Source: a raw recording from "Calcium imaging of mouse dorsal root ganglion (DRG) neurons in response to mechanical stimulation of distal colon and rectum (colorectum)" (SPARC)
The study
Colorectum, spinal nerves and T12 to S1 DRGs are removed together and kept in 32–34°C Krebs solution. The attached colorectum is distended (15 and 60 mmHg), sheared by fluid flow, then given acidic hypertonic solution or inflammatory soup, to characterise its afferents' chemosensitivity and their locations among ganglia.

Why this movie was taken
It is one of many routine recordings, not chosen for what it shows. It films a live L1 ganglion of mouse 20200124 (female, 14.8 weeks, saline group), widefield. VGLUT2 sensory neurons express GCaMP6f (brighter when calcium rises); few of a ganglion's neurons serve the colon. The stimulus, read from the file name, is probably graded distension (15 to 60 mmHg steps); onset times are not recorded. Top: fluorescence as deposited, reduced in size. Bottom: same field, aligned, each spot's rise over baseline relative to its surroundings (black none, white 4%), lightly smoothed; it hides field-wide changes, and movement, focus shifts or debris can light it up; rings or crescents are probably dust. 175 frames, 0 to about 35 s (timed from this mouse's other recordings); one in 12 frames kept, so brief events can be missed. Scale unknown.

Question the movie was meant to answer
Do any neurons in this ganglion change calcium during the recording, and if so which and when?

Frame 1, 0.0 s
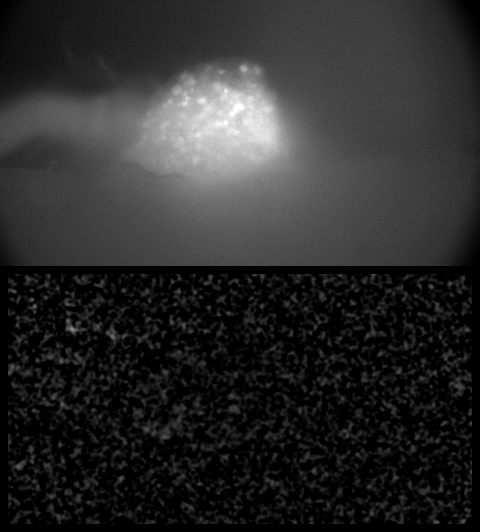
This L1 dorsal root ganglion holds the cell bodies of sensory neurons, packed as round, bright somata in a dome, with a paler bundle of axons (nerve or root) leaving one side. Each neuron has one axon that splits, with one branch running to a peripheral target and the other to the spinal cord. In colonic afferents, wall stretch is known to open mechanically gated channels in the endings. If the resulting spikes invade the soma, voltage-gated calcium channels open and GCaMP6f brightens within a fraction of a second, then fades over roughly a second or more as calcium is cleared. The probable graded distension therefore asks which few somata here serve the colon and at what pressure they are recruited.

At this moment the ganglion looks quiet: no soma-sized spot stands out in the rise-over-baseline view. Some somata are much brighter than their neighbours in the raw fluorescence, but that could reflect more GCaMP6f, a shallower position or higher resting calcium, so it does not by itself mean firing. The weak signals over loose strands outside the ganglion are probably tissue movement, and the faint, diffuse patch near the ganglion's margin lacks the outline of a cell. A calcium change shared by all the neurons would not show in this view.

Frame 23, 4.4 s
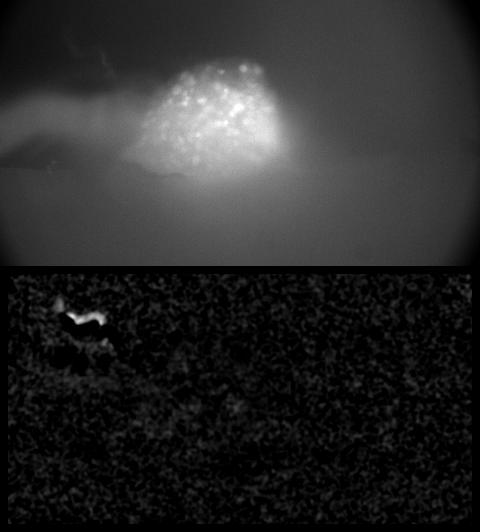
The ganglion's neurons stay quiet over these 4.4 s. No soma brightens and holds above the flicker, and the weak patches over the cell bodies come and go without a cell's outline. Either no colonic afferent has been recruited yet, or its spikes are too few to load a soma with detectable calcium. In other mouse work, tracer from the distal colon labels mainly L6 neurons, with far fewer in T13 to L1 (PMC11263295), so silence here is not surprising.

The tissue itself moves at about 4.2 to 4.4 s. A loose strand outside the ganglion, probably connective tissue, springs away from the nerve, brightening where it arrives and darkening where it left, as displacement does and calcium entry would not. In the same step the ganglion and nerve both dim by about 0.3%. Somata and axons losing the same fraction together points to a small shift or defocus of the whole preparation, not to calcium in particular cells. A tug from the distending colon, passed along the nerve, could do this and would mark the stimulus's onset, but one event cannot exclude bath flow.

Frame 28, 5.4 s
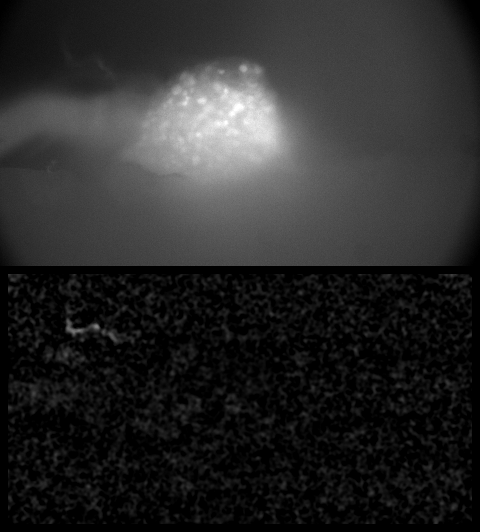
The L1 neurons remain quiet through 5.4 s. The faint haze over the left and central cell bodies sinks toward the level of the flicker and never resolves into a soma that rises and then decays. In a similar preparation, one action potential usually raises DRG-soma GCaMP6f by more than 3%, and the signal takes 1 to 2 s to return (PMC6513768). Such a load would span several of these frames, so firing in a well-resolved neuron is unlikely to have been missed; activity in deeper, blurred cells remains possible.

The whole preparation keeps shifting. The ganglion and nerve dim further together, to about 0.6% below their level at 4.0 s, and do not spring back. The loose strand does: it is back near the nerve by 4.8 s, nearly loses its signal at 5.2 s and has its earlier shape by 5.4 s, as a slack fibre rebounds after one jerk. A lasting shift of ganglion and nerve with a brief recoil of the strand fits a maintained pull, probably from the colon beginning to distend, better than a pulse of bath flow.

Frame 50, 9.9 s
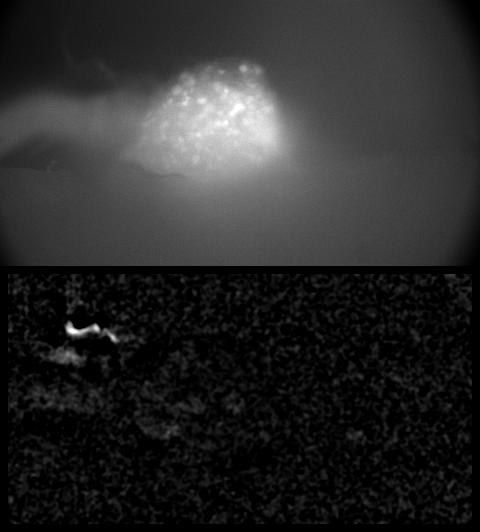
The L1 neurons still show no convincing calcium response by 9.9 s. The diffuse signal over the cell bodies near the nerve, and over a few central ones, has no soma's outline and follows the tissue's position. It fades as the preparation shifts after 4.2 s and returns as the ganglion and nerve brighten together again, gradually from about 7.2 s and with a last small step at about 9.3 to 9.7 s.

The shift therefore lasts about 5 s. In a published recording of the same kind, the colorectum was distended in 5 s steps of 15, 30, 45 and 60 mmHg (PMC6513768), so this probably marks the first and gentlest step, felt through the attached nerve. An afferent recruited by it should have stood out as a compact spot, and none did.

The loose strand holds nearly the same place while its signal builds to 7.6 s, dips slightly, then is strongest at 9.9 s. A patch along the nearby edge of the nerve broadly follows it, which points to shared displacement or a focus shift rather than calcium in axons.

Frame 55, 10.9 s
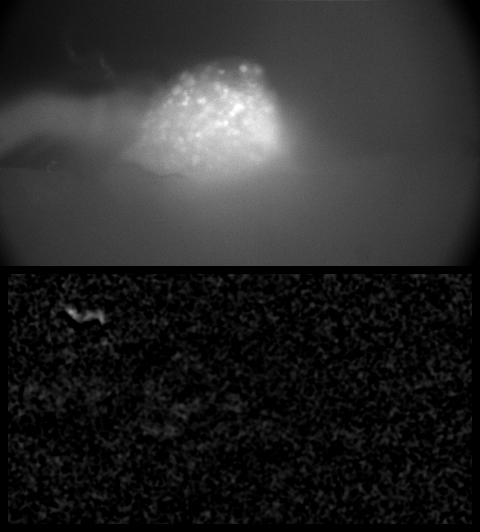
The L1 neurons remain without a convincing calcium response through 10.9 s. The slightly stronger signal at the ganglion's margin at 9.9 s weakens slowly and no soma rises as a compact spot, so it was probably not an afferent being recruited.

The loose strand holds its place until 10.7 s, weakening gradually, then starts to jump away from the nerve by 10.9 s, and the patch at the nerve's edge disappears in the same step. Their joint, abrupt loss supports displacement over axonal calcium, whose fluorescence would decay more gradually. The same kind of jump came about 6.5 s earlier, at the probable first distension. A 5 s step followed by a short rest would bring the second at about this time, so a new pull from the colon is the likeliest cause. The ganglion and nerve have barely dimmed yet. If distension is pulling on them again, they should dim together and stay dim, whereas a pulse of bath flow should move mainly the strand.

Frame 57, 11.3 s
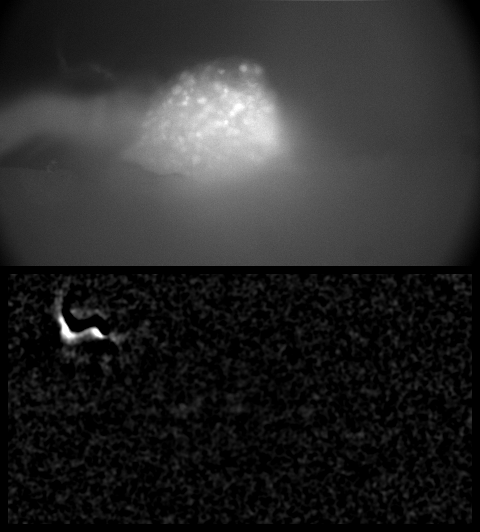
The L1 neurons still show no recruited afferent at 11.3 s: no soma rises as a compact spot. The faint haze over the nerve and the nearby cell bodies weakens over these 0.4 s, leaving only small, ill-defined traces in the central ganglion.

The whole preparation is shifting again. The ganglion and nerve dim by nearly the same amount, about 0.6%, as after the 4.2 s tug, so a change of position or focus explains it better than calcium being cleared from individual neurons. This joint dimming favours a pull on the whole preparation over bath flow acting on the strand alone, and probably marks the start of the second distension step.

The loose strand reverses direction, swinging back toward the nerve. Signal appears on the nerve-facing side at 11.1 s and dominates by 11.3 s, while the far side fades. A slack fibre jerked at its attachment would recoil past its resting place in this way.

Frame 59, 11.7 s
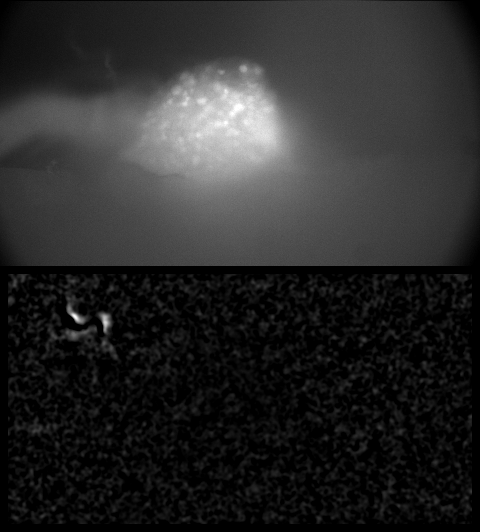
The L1 neurons remain quiet through 11.7 s, with no soma rising as a compact spot. The small traces in the central ganglion linger at 11.5 s and sink to the level of the flicker by 11.7 s. They never took a cell's outline, so they give no evidence of a recruited colonic afferent, although sparse firing in deeper neurons could still go undetected.

The ganglion and nerve keep dimming in step, by about another 0.6%, so the pull that began near 11 s is still building and already exceeds the first one. Each pressure step in the probable distension is higher than the last, and a fuller colon would tug harder on its nerves.

The loose strand reverses again. By 11.7 s it swings partly away from the nerve and toward the ganglion, its nearer end bending more upright. Alternating swings on top of a steady shift suggest a slack fibre recoiling from the jerk, rather than separate pulses of moving bath fluid.

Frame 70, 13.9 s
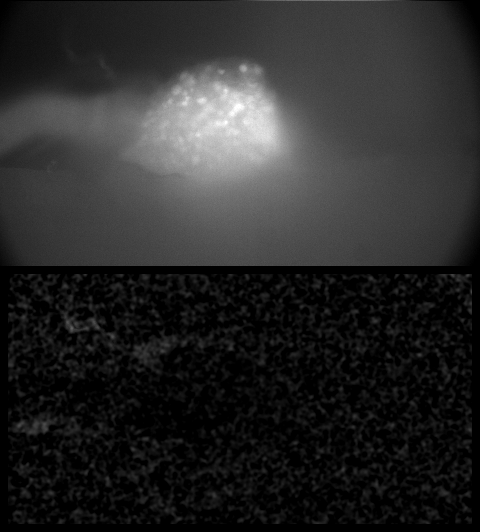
The L1 neurons show no recruited afferent through 13.9 s: no soma rises as a compact spot, and the ganglion's interior stays at or slightly below the flicker.

The preparation is held in its shifted position. The ganglion and nerve have dimmed together by about 1.9% since 10.5 s, levelling off by about 13.7 s, which fits the colon being held at a second, higher pressure. Faint, diffuse patches appear by about 12.1 s and last to 13.9 s: one where the nerve's upper edge meets the ganglion's shoulder, the other below the nerve, beside the dark gap. Calcium in active axons would be expected to follow the nerve's length, so signal confined to its borders more likely reflects the nerve being displaced or slightly defocused. If this is distension, the absence of a compact spot means it recruits no well-resolved neuron here.

The loose strand swings toward the nerve by 12.1 s, nearly loses its signal at about 12.5 s, then returns to much the same place and fades by 13.9 s. Its recoil dies down while the nerve stays shifted.

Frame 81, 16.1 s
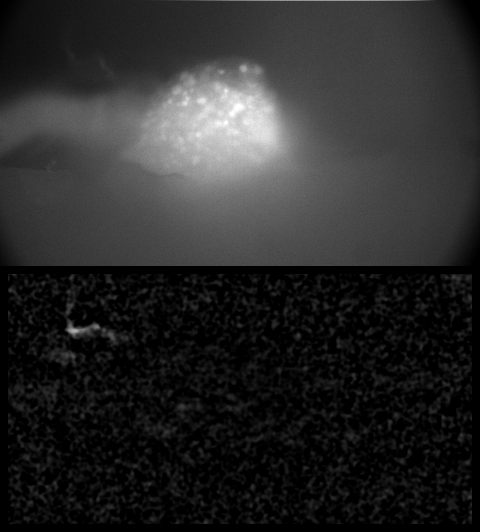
The L1 neurons still show no recruited afferent at 16.1 s. The faint traces in the ganglion's lower left and centre appear only as the tissue returns, lack a soma's outline and resemble those seen before 11 s, so they mark the resting position rather than firing.

The pull on the preparation is released. The patches at the ganglion's shoulder and below the nerve fade together, mostly between 15.7 and 16.1 s, while the ganglion and nerve brighten by the same 1.2%. The shift has lasted about 5 s, as the first did, but was about twice as strong. A stepwise rise, a 5 s hold and a sudden release match a second distension step (probably 30 mmHg) and its drop in pressure, and would be hard to get from bath flow or spontaneous contraction.

The loose strand strengthens by 14.7 s and then holds nearly still through the release, with a faint patch on the nerve edge beside it, much as at 7.6 to 9.9 s. This suggests a preferred resting position, perhaps set by an attachment.

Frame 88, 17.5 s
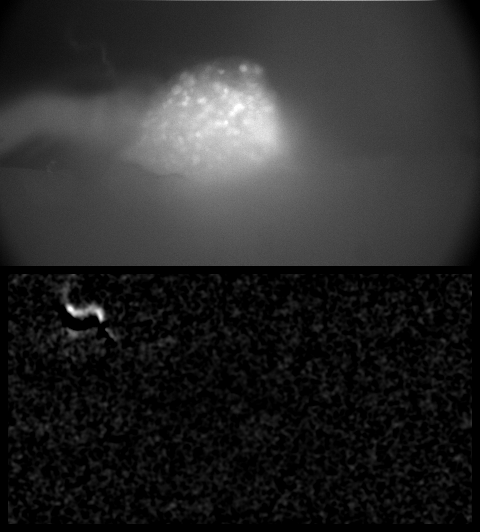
The L1 neurons still show no recruited afferent through 17.5 s. The traces in the ganglion's lower left and centre last about a second while the tissue rests. They stay broad, never take a soma's outline, and sink to the flicker by 17.5 s along with the haze over the nerve, as the ganglion and nerve dim together by 0.8 to 0.9% in 0.2 s. That is the preparation shifting again rather than calcium clearing from particular neurons, though weak activity in deep cells is not excluded.

The loose strand holds its place beside the nerve to 17.1 s, then springs away: it appears in both positions at 17.3 s, probably because the display smooths over time, and mostly in the farther one by 17.5 s. The nerve-edge patch goes with it. Onsets at about 4.2, 11.1 and now 17.3 s are evenly spaced by roughly 6.5 s, with about 5 s of pull and 1.5 s of rest, so this is probably the third distension step.

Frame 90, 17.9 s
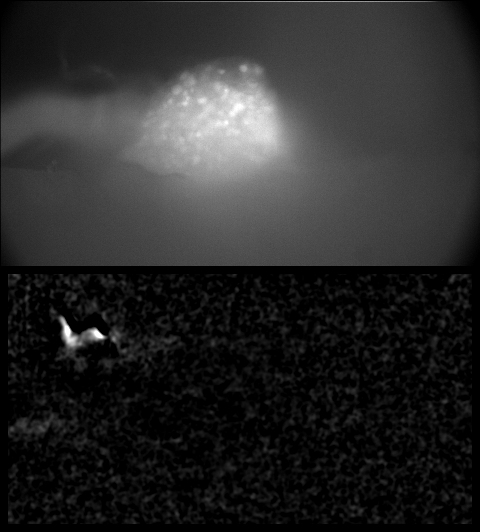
The L1 neurons still show no recruited afferent at 17.9 s: no soma rises as a compact spot, and the nerve and the nearby side of the ganglion sit at or slightly below the flicker.

The third pull takes hold faster than the second. The ganglion and nerve are down by about 1.8% within 0.4 s, and the faint patches at the ganglion's shoulder and below the nerve return by 17.7 s in the same step. Signal along the nerve's borders without a rise along its length again favours displacement or defocus over axonal calcium. Meanwhile the loose strand recoils toward the nerve, appearing in both positions at 17.7 s and almost only in the nearer one by 17.9 s, as it did soon after the jump near 11 s. One stronger tug on the nerve, as expected from a higher distending pressure (probably 45 mmHg), would move ganglion, nerve and strand together. Pressures above about 20 mmHg are considered noxious in mice (PMC6513768), so high-threshold afferents could now be recruited, yet none is seen.

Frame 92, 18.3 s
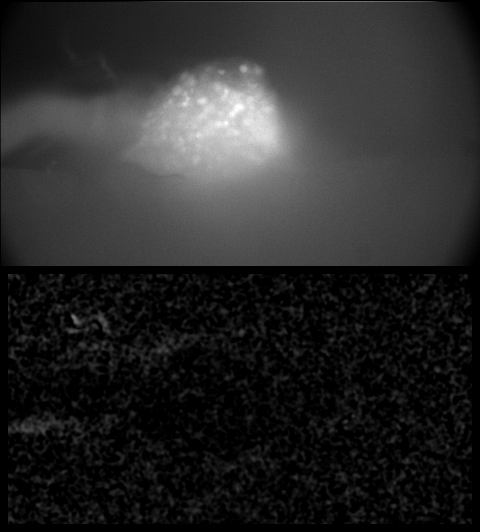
The L1 neurons still show no recruited afferent at 18.3 s: no soma rises as a compact spot, and the side of the ganglion nearest the nerve stays at or slightly below the flicker.

The loose strand swings back away from the nerve, appearing in both positions at 18.1 s and only weakly in the farther one by 18.3 s, with its ganglion-side end more upright. The same reversal and bend came about 0.8 s after the jump at 10.9 s, as now after the one at 17.5 s, so each tug sets off a stereotyped recoil in a slack fibre.

The ganglion and nerve stay dim, and the patches at the ganglion's shoulder and below the nerve persist as the strand's signal collapses. The nerve is therefore held in its displaced position while only the strand keeps swinging, as expected if the colon is being kept at a constant higher pressure. The patches appeared sooner after this jump than after the previous one, in keeping with a stronger, faster pull. Their confinement to the nerve's borders still argues against axonal calcium.

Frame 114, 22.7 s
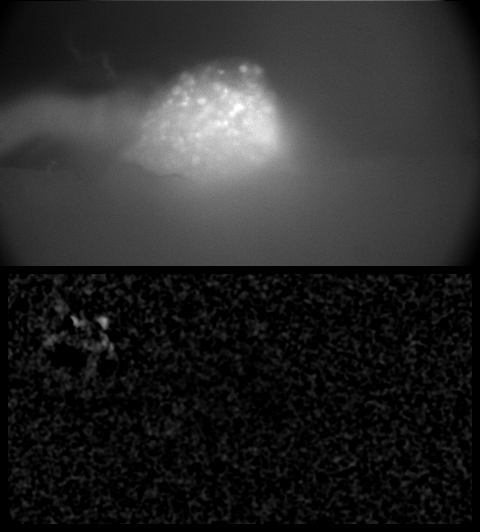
The L1 neurons still show no recruited afferent through 22.7 s. No soma rises as a compact spot, and the ganglion's lower interior, slightly below the flicker from about 20.5 to 21.9 s, is back at its level by 22.7 s. Faint thin arcs over the central ganglion late in the hold vanish on its release, so they follow the tissue's position and are probably dust rather than cells.

The third pull ends after about 5 s, like the others. The patches at the ganglion's shoulder and below the nerve last to about 22.1 s and are gone by 22.7 s, as the ganglion and nerve brighten together by more than 1%. A third hold of the same length, with the patches stronger than in the second, makes a rising staircase of distension the best explanation; spontaneous contraction would not be so regular.

The loose strand, weak and fluctuating until 21.9 s, is strong by 22.7 s, with a patch and a neighbouring dark area on the nerve beside it, which points to displacement. A fourth and highest step (60 mmHg in the published protocol) should pull near 24 s.

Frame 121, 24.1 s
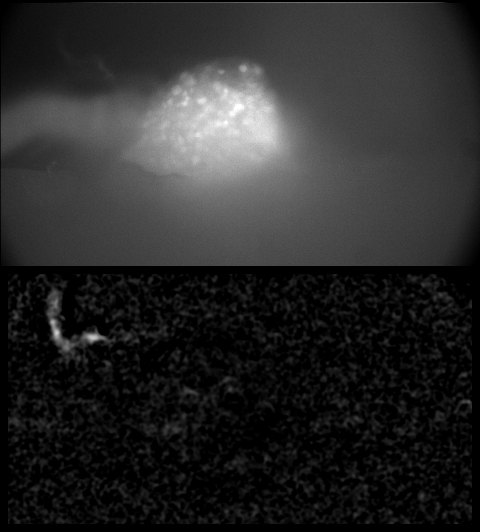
The preparation is pulled a fourth time, on schedule, and the L1 neurons still show no convincing recruited afferent. The ganglion and nerve begin to dim together between 23.9 and 24.1 s, about 6.7 s after the third onset, and the loose strand jumps, now toward the nerve, leaving a dark area on the ganglion-facing side of its new position. Four evenly spaced onsets after shifts of about 5 s match a distension staircase, so this is probably the 60 mmHg step. The strand does not hold still first as it did before: its signal wanes and reshapes from 23.1 s.

In the same step, two small streaks appear in the central ganglion beside bright somata. They are thin rather than soma-shaped, and the image border and a dust mark also shift against the aligned tissue, so the ganglion itself probably moved. Calcium entry should fill a whole soma. The broad trace at the ganglion's lower left, present from about 22.9 s, is the same one that accompanied each earlier rest, favouring tissue position over firing.

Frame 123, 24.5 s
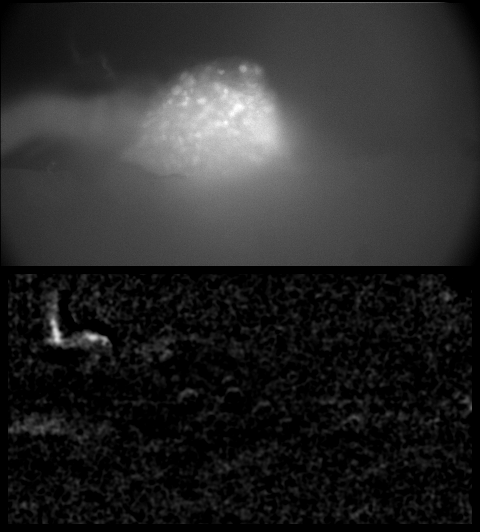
The L1 neurons still show no convincing recruited afferent at 24.5 s. The central streaks outlast the jump but sharpen into thin arcs of similar shape and orientation, without filled somata. Calcium entry should brighten a whole cell body, so they are more likely fixed dust marks displaced relative to the aligned ganglion. The broad lower-left trace fades by 24.3 s, as it has whenever the tissue was pulled from rest.

This is the strongest pull so far. The ganglion and nerve dim together by about 2.2% within 0.8 s, a patch returns below the nerve by 24.3 s and another at the ganglion's shoulder by 24.5 s. The growth of the shift from step to step fits rising pressure in the colon, with its nerve transmitting the load to the ganglion. In a similar preparation, low-threshold afferents fired at every pressure and high-threshold ones from 30 mmHg (PMC6513768), so the lack of a compact spot even now suggests that no stretch-sensitive colonic neuron lies in clear view. The loose strand's signal peaks at 24.3 s, then weakens as it recoils.

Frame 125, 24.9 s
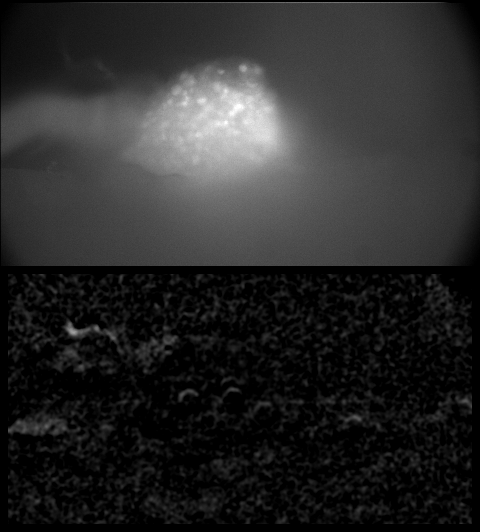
The L1 neurons still show no recruited afferent at 24.9 s. The arcs over the central ganglion persist without filling in as somata, and a similar arc with the same orientation lies beyond the ganglion's edge, where no cell bodies are visible. That makes displaced dust marks a much stronger explanation than calcium entry.

The loose strand's signal collapses by 24.7 s, then returns at 24.9 s as a thinner, weaker, wavy trace shifted slightly away from the nerve and toward the ganglion. A similar shift came about 0.8 s after each of the two previous jumps, so the fourth tug sets off the same broad recoil, though the strand's shape differs.

The ganglion and nerve stay about 2% dimmer than before the tug, and the patches at the ganglion's shoulder and below the nerve persist through the strand's collapse. The nerve is therefore held in its displaced position, as sustained high pressure in the colon would do, while the strand settles.

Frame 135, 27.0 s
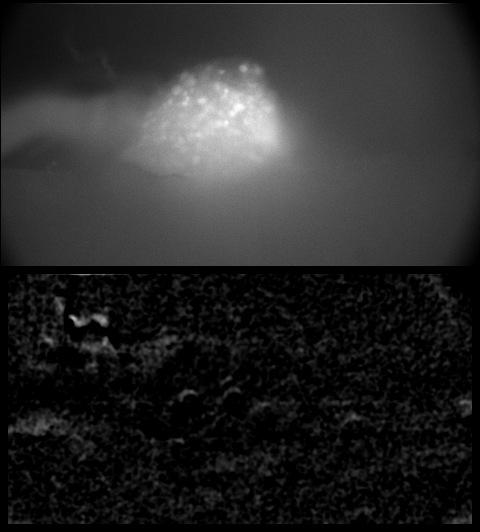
The L1 neurons still show no recruited afferent through 27.0 s: no soma fills in as a compact spot, and the side of the ganglion nearest the nerve stays at or below the flicker. A thin trace along the ganglion's lower edge by 26.6 s follows a tissue border, so it probably reflects slight movement. The central arcs keep their shape for nearly 3 s after the jump without decaying as a calcium transient would, again fitting displaced dust.

The fourth pull is held. The ganglion and nerve stay at an almost constant, dim level, and the shoulder and below-nerve patches persist throughout, consistent with the colon being kept at its highest pressure. About 3 s of steady stretch would give a slowly adapting stretch afferent time to build up calcium in its soma, yet none stands out.

The loose strand nearly loses its signal from 25.3 to 25.9 s, then is strong by 26.4 s, a little farther from the nerve, and holds to 27.0 s. The dark gap between it and a new patch at the nerve's edge points to displacement. It settles sooner than after earlier tugs, but the nerve's hold does not change with it.

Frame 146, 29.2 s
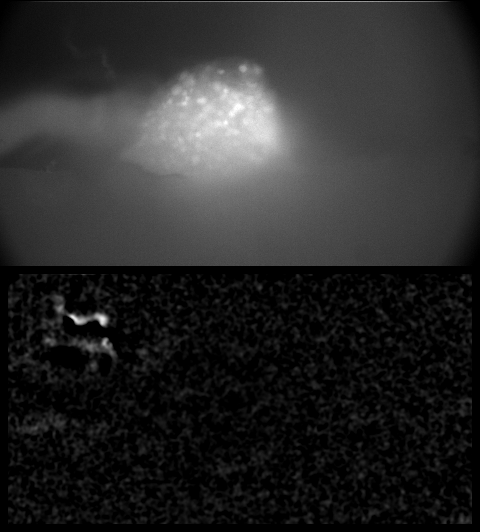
The L1 neurons still show no recruited afferent at 29.2 s; instead, the fourth pull is being released. The ganglion and nerve begin to brighten together at about 29.0 s, 5 s after the pull began. The central arcs hold their shape to 28.8 s, then vanish by 29.2 s together with the matching arc beyond the ganglion, as the image border shifts back. Calcium clearing from separate neurons would fade gradually and at different rates, so this joint loss strongly supports displaced dust.

The patch at the ganglion's shoulder disappears in the same step and the one below the nerve nearly does, as at the end of the two previous holds. Four holds of about 5 s, growing in strength, fit the four-step distension protocol (PMC6513768), and this release probably ends the fourth. If so, no further pull should come near 30.7 s, whereas pulsed perfusion or rhythmic contraction would be expected to continue. The strand and the nerve-edge patch beside it persist, so this local displacement outlasts the ganglion's return.

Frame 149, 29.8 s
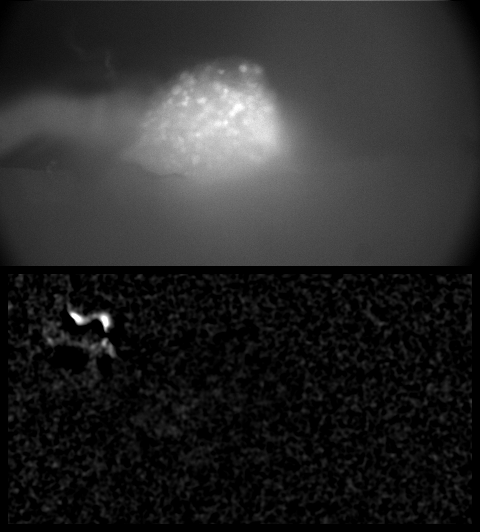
The L1 neurons still show no recruited afferent at 29.8 s. A faint, broad haze appears over the cell bodies at the ganglion's lower left by 29.6 s and persists at 29.8 s, but it barely exceeds the flicker and no soma fills in within it. The same haze was present before the first pull and in each rest between pulls, and faded during each pull. It therefore marks the ganglion lying in its resting position. A neuron excited by distension should do the opposite and brighten during the pulls.

The last trace below the nerve is gone by 29.4 s, and the ganglion and nerve have recovered together by about 2%, completing their return from the fourth pull. They remain slightly dimmer than at the start, as the background does, which suggests bleaching or slow drift. The loose strand stays near its place, flexing slightly and strengthening by 29.8 s, while the nerve-edge patch beside it persists.

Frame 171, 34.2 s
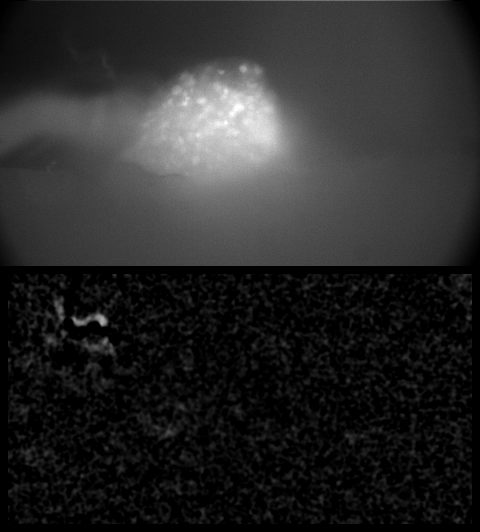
The L1 neurons still show no convincing recruited afferent through 34.2 s. The haze over the lower-left cell bodies fluctuates, nearly fading at 32.0 s and returning by 32.8 s, with a small, slightly denser trace by 34.2 s. That trace barely exceeds the flicker and fills no soma. The haze lasts because the tissue now stays at rest, as it did at the start, so neither firing nor a new event is needed to explain it, though weak activity in deep neurons is not excluded.

No fifth pull comes near 30.7 s. The ganglion and nerve keep a constant brightness from 29.8 s, and the shoulder and below-nerve patches do not reappear. A drive that stops after four growing steps is what a programmed distension would give; steady perfusion pulses or spontaneous colon contractions would not be expected to stop there. The loose strand loses most of its signal by 30.6 s, is weakest around 31.2 s, then slowly regains it in much the same place, with the nerve-edge patch waning and returning beside it, so it is probably drifting or settling.

